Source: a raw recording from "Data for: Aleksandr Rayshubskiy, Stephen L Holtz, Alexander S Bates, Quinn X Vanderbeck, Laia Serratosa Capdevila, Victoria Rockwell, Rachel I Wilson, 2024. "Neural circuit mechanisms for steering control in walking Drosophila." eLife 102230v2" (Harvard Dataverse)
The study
The deposit holds 177 two-photon trials of the Drosophila central complex, from four experimental and four control flies. File labels suggest GCaMP6f in E-PG compass neurons and the ATP-gated channel P2X2 in P-EN1 neurons; controls apparently lack the P-EN1 driver. All of this is inferred.

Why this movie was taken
It is one trial of many, collected to image E-PG calcium while pump puffs (presumably ATP) are meant to activate P-EN1 neurons. Experimental fly 17, trial 22; living fly, inferred tethered on a ball. Top: green, inferred GCaMP6f; magenta, red detector, source unknown. Bottom: green dF/F of the same field, black-red-yellow-white for 0 to 3.0; F is each pixel's 20th percentile, divisor floored in dim areas. Inferred puffs at 10.0, 29.4, 41.1 and 52.2 s; substance, dose and site unrecorded. 250 frames, 0.2421 s each, 0 to 60.5 s. Each frame averages 3 volumes of 16 planes (nominal 4 um step), so depths overlap. Smoothed, no motion correction: brain movement can change dF/F, and dim mottling may be noise. Neuropil unnamed (possibly the ellipsoid body, oblique); scale and orientation unknown. Walking not shown.

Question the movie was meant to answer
Does the green signal change over the trial, where, and does any change relate in time to the puffs?

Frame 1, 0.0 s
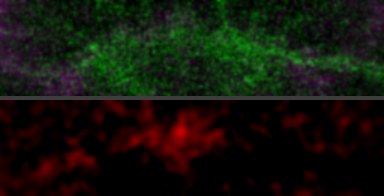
The E-PG compass neurons appear here as an arching band of GCaMP6f-labelled neuropil, possibly the ellipsoid body seen obliquely. In other work, E-PG arbors tile this ring, and recurrent excitation with broad inhibition confines activity to one calcium "bump" that tracks heading. E-PGs excite P-EN neurons in the protocerebral bridge, and P-EN1 cells, which also carry turning signals, project back to the ring one step offset. When P-EN1 cells on one side are more active, they push the bump around. Flies lack native P2X2, so puffed ATP should depolarise mainly the cells made to express it. If P-EN1 cells carry it here, the trial asks whether driving them shifts or reshapes E-PG activity.

Ten seconds before the first inferred puff, the E-PG population already seems unevenly active: dF/F is modestly raised in one patch near the crest of the arch, while much of the far flank sits near its baseline. This is probably a spontaneous bump, though one frame cannot show that it persists or follows heading. The brighter raw GCaMP6f on both shoulders need not mean more calcium, since it also reflects arbor density and indicator level. The weaker, scattered dF/F outside the arch may be noise.

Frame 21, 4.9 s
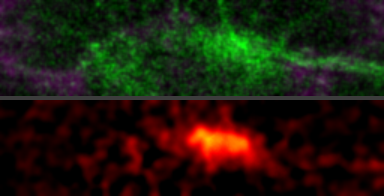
The E-PG population moves its activity along the arch and strengthens it about five seconds before the first inferred puff, so ATP cannot be the trigger. For roughly three seconds, a weak, fluctuating patch of raised dF/F persists from the crest toward the shoulder opposite the fibre tract, which supports the spontaneous bump suggested earlier. By 4.1 s that activity has shifted past the crest toward the tract-side shoulder, and by 4.9 s a compact, much stronger peak sits there while the opposite shoulder is fading toward baseline. The brain slips sideways by almost 1% of the field width around 4.4 s, in both detectors, just as the burst begins. It has largely slipped back by 4.9 s while dF/F and raw GCaMP6f on the shoulder are still rising, so calcium explains the burst better than displacement.

In other work, turning drives such shifts through P-EN input, and bump strength can rise with turning speed (PMC5440168). The slip probably marks the fly starting to move, but without behaviour that is a guess; drift of the bump while standing is also possible.

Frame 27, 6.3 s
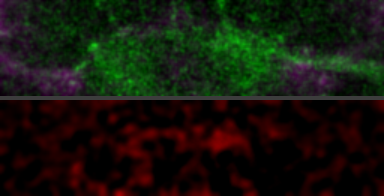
The E-PG population lets its strong burst of activity collapse where it stands, almost four seconds before the first inferred puff. Calcium on the tract-side shoulder climbs a little further to a peak near 5.1 s, then falls steadily, and by 6.1 s the shoulder is almost level with its surroundings, with only a faint patch there at 6.3 s. Raw GCaMP6f dims at the same spot while the tract holds its place, so this is probably a real loss of calcium.

Most E-PG firing there probably dropped soon after the peak, because GCaMP6f takes a few tenths of a second to decay and smoothing stretches the fall. No comparably strong peak appears elsewhere on the visible arch, which favours weakening over a move along it. In other work, bumps often shrink when a fly stops, so a brief turn or walking bout may have ended. The bump could also have moved to a part of the ring outside the field.

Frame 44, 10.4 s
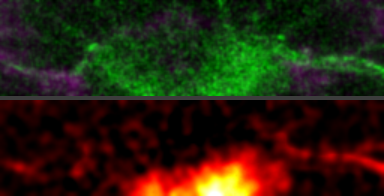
The E-PG population suddenly swings its activity back round the ring and produces its strongest signal yet within about 0.4 s of the inferred puff at 10.0 s. From about 7 s a weak patch had passed from near the crest down the tract-side shoulder, along the lower margin at about 8.5 s and onto the opposite flank, where it peaked near 9.0 s; a modest bump still sat there at 9.7 s. By 10.2 s dF/F climbs at the lower margin, with a second patch low on the tract-side flank, and by 10.4 s the peak lies on that flank while the opposite flank fades. This fits ATP-driven P-EN1 cells exciting E-PGs and pulling the bump to a new site, but the activity was already mobile, so a spontaneous or puff-startled turn could contribute.

Raw GCaMP6f brightens there too. One strand of the tract starts to brighten while the strand beside it stays level and in place, and the brain does not slip sideways, so calcium in neurites of the recruited cells is likelier than a shift of focus. The peak meets the field edge, so its true centre and extent are unknown.

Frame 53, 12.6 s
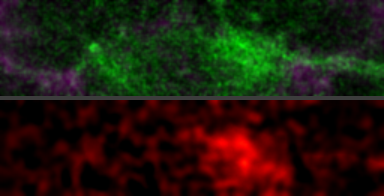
The E-PG population lets its post-puff surge collapse and re-forms a weaker bump further up the tract-side flank. Calcium low on that flank climbs to a peak near 10.9 s, about 0.9 s after the inferred puff, and stays high at 11.2 s before dropping steeply by 11.7 s. The weaker lobe along the lower margin holds until about 11.4 s, reaching toward the opposite flank. As it fades, activity rises on the tract-side shoulder, peaks there near 12.1 s and is weakening by 12.6 s. Raw GCaMP6f brightens on the shoulder too.

If ATP drove P-EN1 cells, their extra drive probably faded as ATP diffused away or was broken down, letting the ring's own excitation and inhibition carry the bump onward. A turn by the fly could do the same.

One strand of the tract about doubles in brightness with the surge and fades with it, while its neighbour stays constant and in place, so calcium in the active cells' neurites is the likely source. A bead beside the tract and a fibre on the opposite side also gain signal, so a small focus change cannot be excluded.

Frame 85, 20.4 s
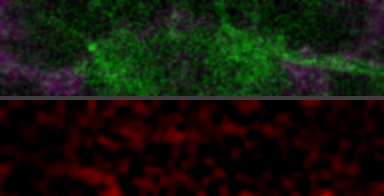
The E-PG population settles into a weak, intermittent activity pattern, with no surge like the one after the puff in the moments sampled here. Calcium on the tract-side shoulder falls by 13.8 s and is faint by 15.3 s. Modest activity then returns from the crest to that shoulder at 16.5 s, is nearly gone at 17.7 s and returns more weakly at 19.2 s. By 20.4 s that shoulder is near baseline, and only a slight rise remains low on the opposite flank, too weak to call a relocated bump.

The ring has probably returned to its own low-drive state, with any ATP effect largely over within a few seconds. A fly standing or walking little could produce the same weak bump. The near-blank moments do not prove that E-PGs fell silent, because dF/F is measured against each pixel's own low level and the bump may sit outside the field. Raw GCaMP6f also dims on the tract-side shoulder while the tract holds its place, so movement alone is an unlikely cause.

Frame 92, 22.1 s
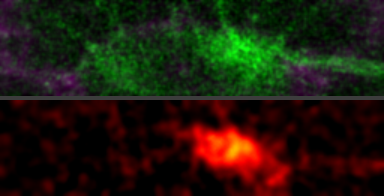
The E-PG population ignites a strong, compact bump on the tract-side shoulder about 12 s after the first inferred puff and 7 s before the next, so a puff is an unlikely trigger. Activity stays near baseline until about 21.6 s, then dF/F rises steeply at 21.9 s and again at 22.1 s. It already spans the crest side to lower shoulder when it appears, so the bump seems to grow in place rather than sweep in, though a fast jump between frames could be missed. Raw GCaMP6f brightens there while the tract holds its place, supporting a calcium rise.

Recurrent excitation probably amplified a small input, perhaps as the fly began walking or turning, while broad inhibition kept activity local. The opposite flank's slight dimming fits that inhibition but does not prove it. Because this burst resembles the one near 5 s, surge timing alone is weaker evidence that ATP caused the response after 10 s.

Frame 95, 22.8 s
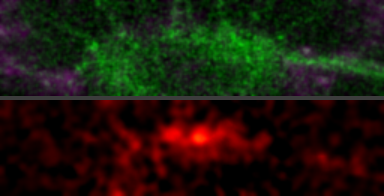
The E-PG population shifts its bump off the tract-side shoulder toward the crest, weakening as it goes, more than six seconds before the next inferred puff. Calcium on the shoulder falls slightly by 22.4 s. By 22.6 s, dF/F stretches from that shoulder across the crest, and by 22.8 s the shoulder has faded, leaving a weaker peak near the crest and only faint, scattered signal down the opposite flank. Unlike the collapse near 6 s, this decline comes with a rise next door. Raw GCaMP6f agrees, dimming on the shoulder and brightening from the crest to the opposite flank.

Neighbouring E-PGs were probably recruited as the earlier ones were released, as when P-EN input pushes the bump during a turn. The broad intermediate stage may partly be GCaMP6f's slow decay overlapping new activity. The tract sharpens and a bead appears beside it at 22.8 s, so a focus shift may exaggerate the weakening.

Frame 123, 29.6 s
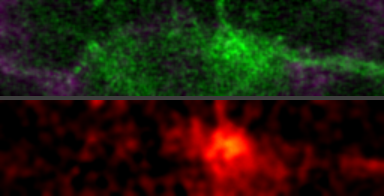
The E-PG population builds a strong bump across the crest before the second inferred puff, then shifts it onto the tract-side shoulder as the puff arrives. The earlier crest bump has faded by 24.1 s, leaving faint signal on the opposite flank, and the arch stays near baseline through about 28 s. By 28.4 s modest activity spans the crest and inner shoulder, and by 29.2 s, just before the puff at 29.4 s, dF/F there has climbed to about 2. By 29.6 s the crest has dropped by more than half and the weaker peak sits nearer the tract, with the flank below it starting to brighten.

Recurrent excitation probably restarted the bump, perhaps as the fly moved, since the brain slips slightly sideways as it grows. ATP cannot explain its onset. The jump off the crest, by contrast, first shows in the frame after the puff, so ATP-driven P-EN1 cells could have caused it, although a turn by the fly remains possible after only 0.2 s. The fibre above the shoulder and part of the tract also gain dF/F, probably calcium in neurites of the active cells.

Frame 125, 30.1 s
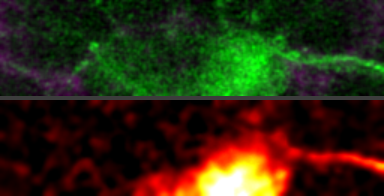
The E-PG population drives its bump from the tract-side shoulder down to the lower flank and intensifies it sharply within 0.7 s of the inferred 29.4 s puff. By 29.9 s the shoulder peak has given way to a stronger one at the lower margin. By 30.1 s dF/F reaches the display ceiling there, with a weaker lobe spreading along the margin toward the opposite flank.

After the first puff, activity surged in nearly the same place at a similar delay, although the bump had started on the opposite flank. That convergence strengthens the case for ATP: locally excited P-EN1 cells probably force the ring toward a fixed site. In other work, focal P-EN activation in the bridge moved the bump to predictable positions.

Raw GCaMP6f brightens low on the flank too. The same tract strand as after the first puff doubles in brightness while its neighbour stays level, and the fibre above the shoulder fades as the bump leaves that sector. Both patterns fit calcium moving between neurites of different E-PGs better than a shift of focus, though the opposite fibre also gains a little signal. The peak is cut off by the field edge.

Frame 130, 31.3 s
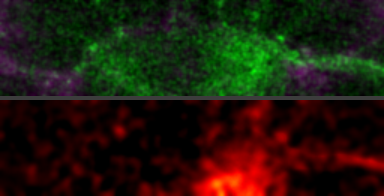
The E-PG population brings its second post-puff surge to a peak low on the tract-side flank, then shuts it down in place. Calcium there is highest at 30.4 s, about 1 s after the inferred puff, and still strong at 30.6 s, as the weaker lobe along the lower margin toward the opposite flank reaches its widest. Both then fade quickly, leaving a modest patch by 31.3 s, with raw GCaMP6f dimming too.

This rise and fall closely matches the first post-puff surge, which favours a puff-locked response over a chance turn. E-PG firing probably dropped soon after the peak, leaving GCaMP6f to decay, perhaps as ATP cleared and P-EN1 drive waned; ring inhibition may have helped. Faint activity reaches up the shoulder, but no bump has clearly re-formed there yet.

The bright tract strand dims in step with the flank while its neighbour does not change, as expected if it carries neurites of the cells in the surge. A pump-linked movement of the brain would be unlikely to affect one strand only.

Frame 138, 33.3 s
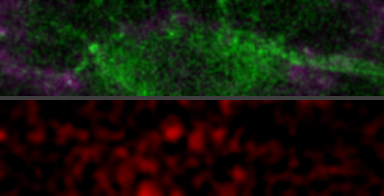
The E-PG population finishes shutting down its post-puff surge and settles near baseline without rebuilding a clear bump. Calcium low on the tract-side flank is down to about a fifth of its peak by 31.6 s and is almost gone by 32.1 s, less than 3 s after the inferred puff. A faint patch on the inner tract-side shoulder around 32.3 to 32.6 s then thins into scattered signal near the crest, barely above noise.

After the first puff, a stronger bump formed on that shoulder about 2 s later. The surge therefore repeats better than its aftermath, as expected if ATP briefly forces the ring and the fly's own turning or walking drive decides what follows. That is a guess without behaviour.

Weak dF/F lingers at the lower margin of the opposite flank from 32.1 to 33.3 s, where raw GCaMP6f is also fairly bright. This could be the edge of a small bump lying mostly outside the field, so E-PG silence cannot be assumed.

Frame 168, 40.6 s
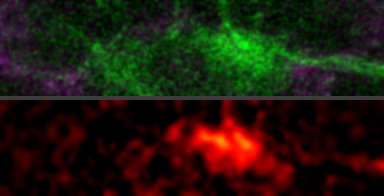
The E-PG population stays quiet for at least five seconds, then ignites a strong bump on the tract-side shoulder almost a second before the inferred 41.1 s puff, so ATP is an unlikely trigger. Activity is close to baseline from 34.5 s to about 39.9 s. It appears abruptly at 40.3 s, already spanning the shoulder and outer flank. By 40.6 s it is stronger, with two adjoining peaks, and reaches toward the crest; raw GCaMP6f brightens with it.

As near 22 s, recurrent excitation probably amplified a small input. The brain slips sideways by almost 1% of the field width at 40.6 s, as it did at the start of the burst near 5 s, so the fly probably began to move. The bump seems to light up in place rather than sweep in, though a faster arrival between frames could be missed.

The fibre above the shoulder gains dF/F again, this time before any puff, so its gain near 29.6 s need not have been caused by the pump. Calcium in neurites could explain both. The slip may exaggerate the spread toward the crest, and the bead on the opposite flank fades with it.

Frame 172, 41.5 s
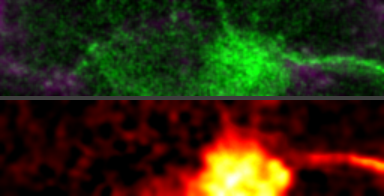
The E-PG population reverses its bump's direction and throws it onto the lower tract-side flank within about 0.4 s of the inferred 41.1 s puff. Before the puff the bump was edging the other way, with its peak shifting toward the crest by 40.8 s and staying there at 41.1 s. By 41.3 s dF/F has swung back onto the tract-side shoulder and reaches down the flank. By 41.5 s it nears the display ceiling low on that flank while the crest goes quiet, and raw GCaMP6f brightens with it.

This is the third surge at nearly the same site and delay, each from a different starting bump. ATP-driven P-EN1 cells probably override the ring's current state, recruiting E-PGs at a fixed site while inhibition silences the rest.

The brain slipped sideways as the earlier shoulder bump formed but does not at the puff, which speaks against a startled movement, though it cannot exclude a turn. By 41.5 s one tract strand brightens strongly while its neighbour stays level, so the tract's gain is probably calcium in the recruited cells' neurites and not a change of focus. The field edge again cuts the surge off.

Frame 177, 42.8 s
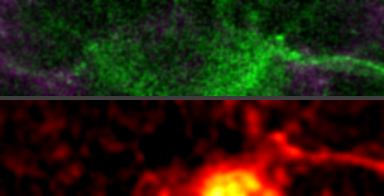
The E-PG population carries its third post-puff surge to a peak low on the tract-side flank, then begins to shut it down there. dF/F reaches the display ceiling from 41.8 to 42.3 s and saturates most widely around 42.0 s, about 0.9 s after the inferred puff. A weaker lobe extends along the lower margin. By 42.5 s the active area is shrinking from its upper side, and by 42.8 s a smaller but still strong patch remains, with raw GCaMP6f dimming too.

The repeated site and timing strengthen the case for a puff-locked response, probably a brief P-EN1 drive that fades as ATP clears. The shrinkage toward the field edge could also mean that part of the bump is moving out of view.

The tract strand that brightened after the earlier puffs does so again, to more than twice its starting level, while its neighbour stays flat. Beads beside the tract gain dF/F until about 42.3 s, after the flank's upper part has begun fading. Delayed calcium in neurites explains both better than a focus shift, which should affect neighbouring structures together.

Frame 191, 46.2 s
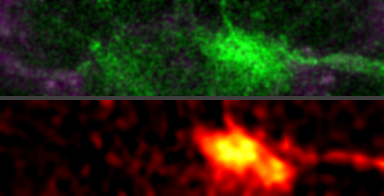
The E-PG population lets the third post-puff surge fade to a weak but steady residue, then fires a new strong burst higher up, on the tract-side shoulder. Calcium low on that flank drops steeply by 43.2 s, then holds at roughly a fifth of the surge's level until 45.7 s. By 45.9 s the residue brightens and spreads up the outer flank, and by 46.2 s dF/F jumps to two adjoining peaks on the shoulder, where raw GCaMP6f brightens strongly. The burst comes 5 s after the inferred puff, well after the surge collapsed, so direct ATP drive is an unlikely cause.

The residue lasts too long for GCaMP6f decay, so it is probably a weak bump held by recurrent excitation, or lingering ATP. A new input then amplified and shifted the activity. The brain slips sideways as the burst starts, as it did before the shoulder bump near 40.6 s, so that input probably came with the fly moving. The shoulder has hosted most of the bursts outside the surges, so the ring may be returning to the fly's heading once P-EN1 drive wanes. That is a guess without behaviour.

The fibre above the shoulder and the tract also gain dF/F, probably through neurite calcium, though the slip may contribute.

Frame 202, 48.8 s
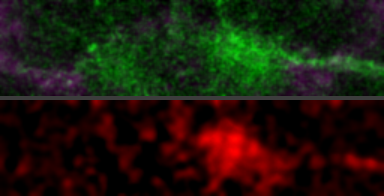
The E-PG population drives its unprompted burst to a peak on the tract-side shoulder, then lets it wane in place over about two seconds. dF/F reaches the display ceiling near 46.7 s, is still high at 47.1 s, falls to a moderate level by 47.9 s, lingers there to 48.4 s and is weak by 48.8 s. Raw GCaMP6f dims with it, and no new peak appears elsewhere on the visible arch.

The lingering middle phase outlasts what GCaMP6f decay alone would probably give, so E-PG firing likely tapered rather than stopped. Recurrent excitation may have held the bump while its drive weakened, perhaps as the fly slowed.

This burst, over 5 s after a puff, matches the surges' display-ceiling strength. Their repeated site and delay are therefore better evidence for ATP than their size.

The fibre above the shoulder and the tract gain dF/F until about 47.1 s, then fade with the bump. That favours calcium in connected neurites, although a small focus shift could contribute.

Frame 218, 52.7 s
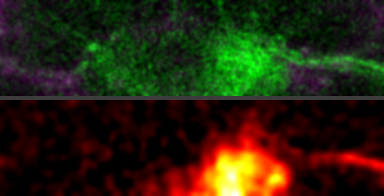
The E-PG population briefly rekindles its shoulder bump, lets it die down, then surges low on the tract-side flank within about 0.5 s of the inferred 52.2 s puff. At 49.6 s a compact flare stands on the shoulder, too early for this puff to cause it, but it is much weaker by 50.1 s and close to baseline by 52.0 s. By 52.7 s dF/F reaches the display ceiling at the lower margin, and raw GCaMP6f brightens there.

This fourth surge at a similar site and delay rises from almost no visible bump. ATP-driven P-EN1 cells therefore probably recruit these E-PGs directly, rather than only pushing an existing bump, unless one lay outside the field.

The fibre above the shoulder gains dF/F with the flare but not with the surge, suggesting that it serves the shoulder's E-PGs. One tract strand does the reverse, brightening with the surge while its neighbour stays level, so it probably serves the flank's E-PGs. The brain does not slip sideways at the puff. A startled turn remains possible.

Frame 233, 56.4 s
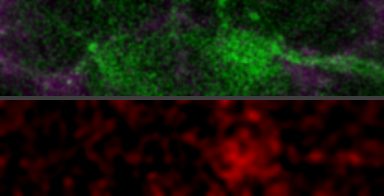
The E-PG population shuts down its fourth post-puff surge, then holds a weaker bump higher on the tract-side flank before letting it fade. Calcium at the lower margin is still at the display ceiling at 53.5 s, 1.3 s after the inferred puff, but drops sharply by 53.9 s, a decline timed much like the earlier ones. By 54.4 s moderate activity is centred nearer the shoulder. It barely changes to 55.2 s, weakens by 55.9 s and is faint at 56.4 s, with raw GCaMP6f dimming too.

That plateau is too flat to be GCaMP6f decay alone, so E-PGs there probably kept firing. As after the first puff, the bump climbs back once P-EN1 drive presumably wanes, probably held by recurrent excitation until its input fell. Aftermaths still differ between puffs, so the fly's own state may shape them.

The bright tract strand and nearby beads fade along with the surge while the neighbouring strand stays level, which fits falling calcium in neurites better than a relaxing focus shift.

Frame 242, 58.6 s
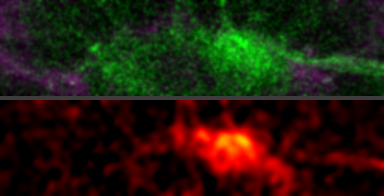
The E-PG population revives its fading bump, then strengthens it and shifts it up the tract-side flank onto the shoulder and toward the crest. The fade at 56.4 s was therefore a dip rather than the end of that activity. By 56.9 s moderate activity is back, and it fluctuates without a clear trend to 57.8 s, sitting rather low with a side patch on the outer flank. It intensifies by 58.3 s. By 58.6 s its peak is on the upper shoulder, with a weaker extension to the crest, as the lower flank dims. Raw GCaMP6f brightens on the upper shoulder too.

This begins well over 4 s after the last inferred puff and moves away from the surge site, so direct ATP drive is unlikely. Recurrent excitation probably held a weak bump until a new input amplified and shifted it. The brain slips sideways by about half a percent of the field width from about 58 s, as it did at the start of several earlier bursts, so the fly probably moved. The slip is far smaller than the bump's climb from the flank to the shoulder, so it can exaggerate the shift only slightly.

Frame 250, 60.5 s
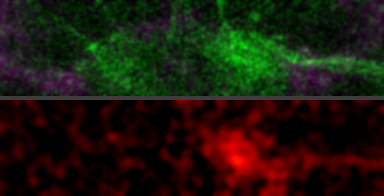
The E-PG population builds its revived bump to a strong peak on the upper tract-side shoulder, then shuts it down there. A weaker extension toward the crest lasts from 58.8 s to about 60 s, but the bump stays on the shoulder rather than moving on. dF/F climbs to about 2.5 at 59.5 s, over 7 s after the last inferred puff, then falls from 59.8 s to a weak patch by 60.5 s. Raw GCaMP6f dims too. Recurrent excitation probably amplified a passing input, and the drop is fast enough that most firing likely stopped abruptly. The fibre above the shoulder rises and fades with the bump, again suggesting connected neurites.

Across the trial, unprompted bursts favour this shoulder, and several begin as the brain slips sideways, probably with movement of the fly. All four puffs are instead followed, without such a slip, by surges low on the flank, peaking about 1 s later. That supports ATP-driven P-EN1 input over startle or pump-linked movement, but this trial alone cannot exclude them.

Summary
In other work, E-PG neurons hold one calcium bump that tracks heading: recurrent excitation sustains it, broad inhibition confines it, and P-EN input, returned to the ring with an offset, moves it (PMC9477501, PMC5440168). Here E-PG activity was intermittent. A weak patch near the crest at 0 s gave way to a strong burst on the tract-side shoulder, peaking near 5.1 s. Similar bursts, not explained by a recent puff, arose there or at the crest near 22, 29.2, 40.6, 46.7, 49.6 and 59.5 s, often after near-baseline periods. The brain slipped sideways by up to about 1% of the field width at the start of several of them (near 4.4, 40.6, 46 and 58.5 s), so the fly probably moved then, although behaviour is not shown.

After the inferred puffs at 10.0, 29.4, 41.1 and 52.2 s, activity instead surged low on the tract-side flank within about 0.5 to 0.7 s, peaked about 1 s after each puff, and mostly collapsed within 2 to 3 s, without such a slip. ATP-driven P-EN1 cells probably imposed these surges briefly. The ring then resumed its own activity: a bump re-formed higher up after the first and fourth puffs, a weak residue stayed low on the flank after the third, and almost nothing followed the second.

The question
Yes, the GCaMP6f signal changes, both on the tract-side shoulder (4.9, 22.1, 46.2 and 59.5 s) and low on the same flank (10.4, 30.1, 41.5 and 52.7 s). The low-flank surges follow all four inferred puffs at a similar delay, from different starting states, whereas shoulder bursts have no consistent relation to puffs. The reversal between 41.1 and 41.3 s shows this best. A focus shift is an unlikely cause, because one strand of the tract roughly doubles in brightness with each surge while the strand beside it does not change; a fibre on the opposite side also gains a little, so a small contribution remains possible. In another trial of this fly all six puffs gave the same surge, and in one trial of a second experimental fly puffs also raised a repeatable site at the lower margin. One trial from each of two control flies showed no repeatable puff response, although dF/F was lower there and the fields differ. That favours ATP acting through P-EN1 cells. The substance, dose and walking are unrecorded, and the field edge hides the surges' true size and extent.

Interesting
1. The fourth surge arose from almost no visible bump. P-EN1 input may ignite E-PG activity, not just push an existing bump. Confidence is low to moderate, since a bump could have lain outside the field. Imaging the whole ring while puffing during quiet and active periods would test this.

2. Unprompted bursts repeatedly returned to one shoulder after quiet gaps of several seconds, often just as the brain slipped sideways. The ring may keep a heading memory below detection and light up when the fly moves, or the fly may have kept a steady heading while its drive varied. Confidence is moderate for the pattern and low for the cause. Recording ball rotation and any visual cue, or rotating a cue during quiet periods, would help.

3. Different fibres brightened with different sectors. One tract strand followed the low-flank surges, a second strand and the fibre above the shoulder followed shoulder bursts (46.2 and 59.5 s), and a third strand followed neither. E-PG neurites may be bundled by ring sector, so a tract could report bump position. Confidence is moderate for the pattern and low to moderate for the anatomy. Photoactivatable GFP tracing, or sparse labelling with motion-corrected imaging, could test it.

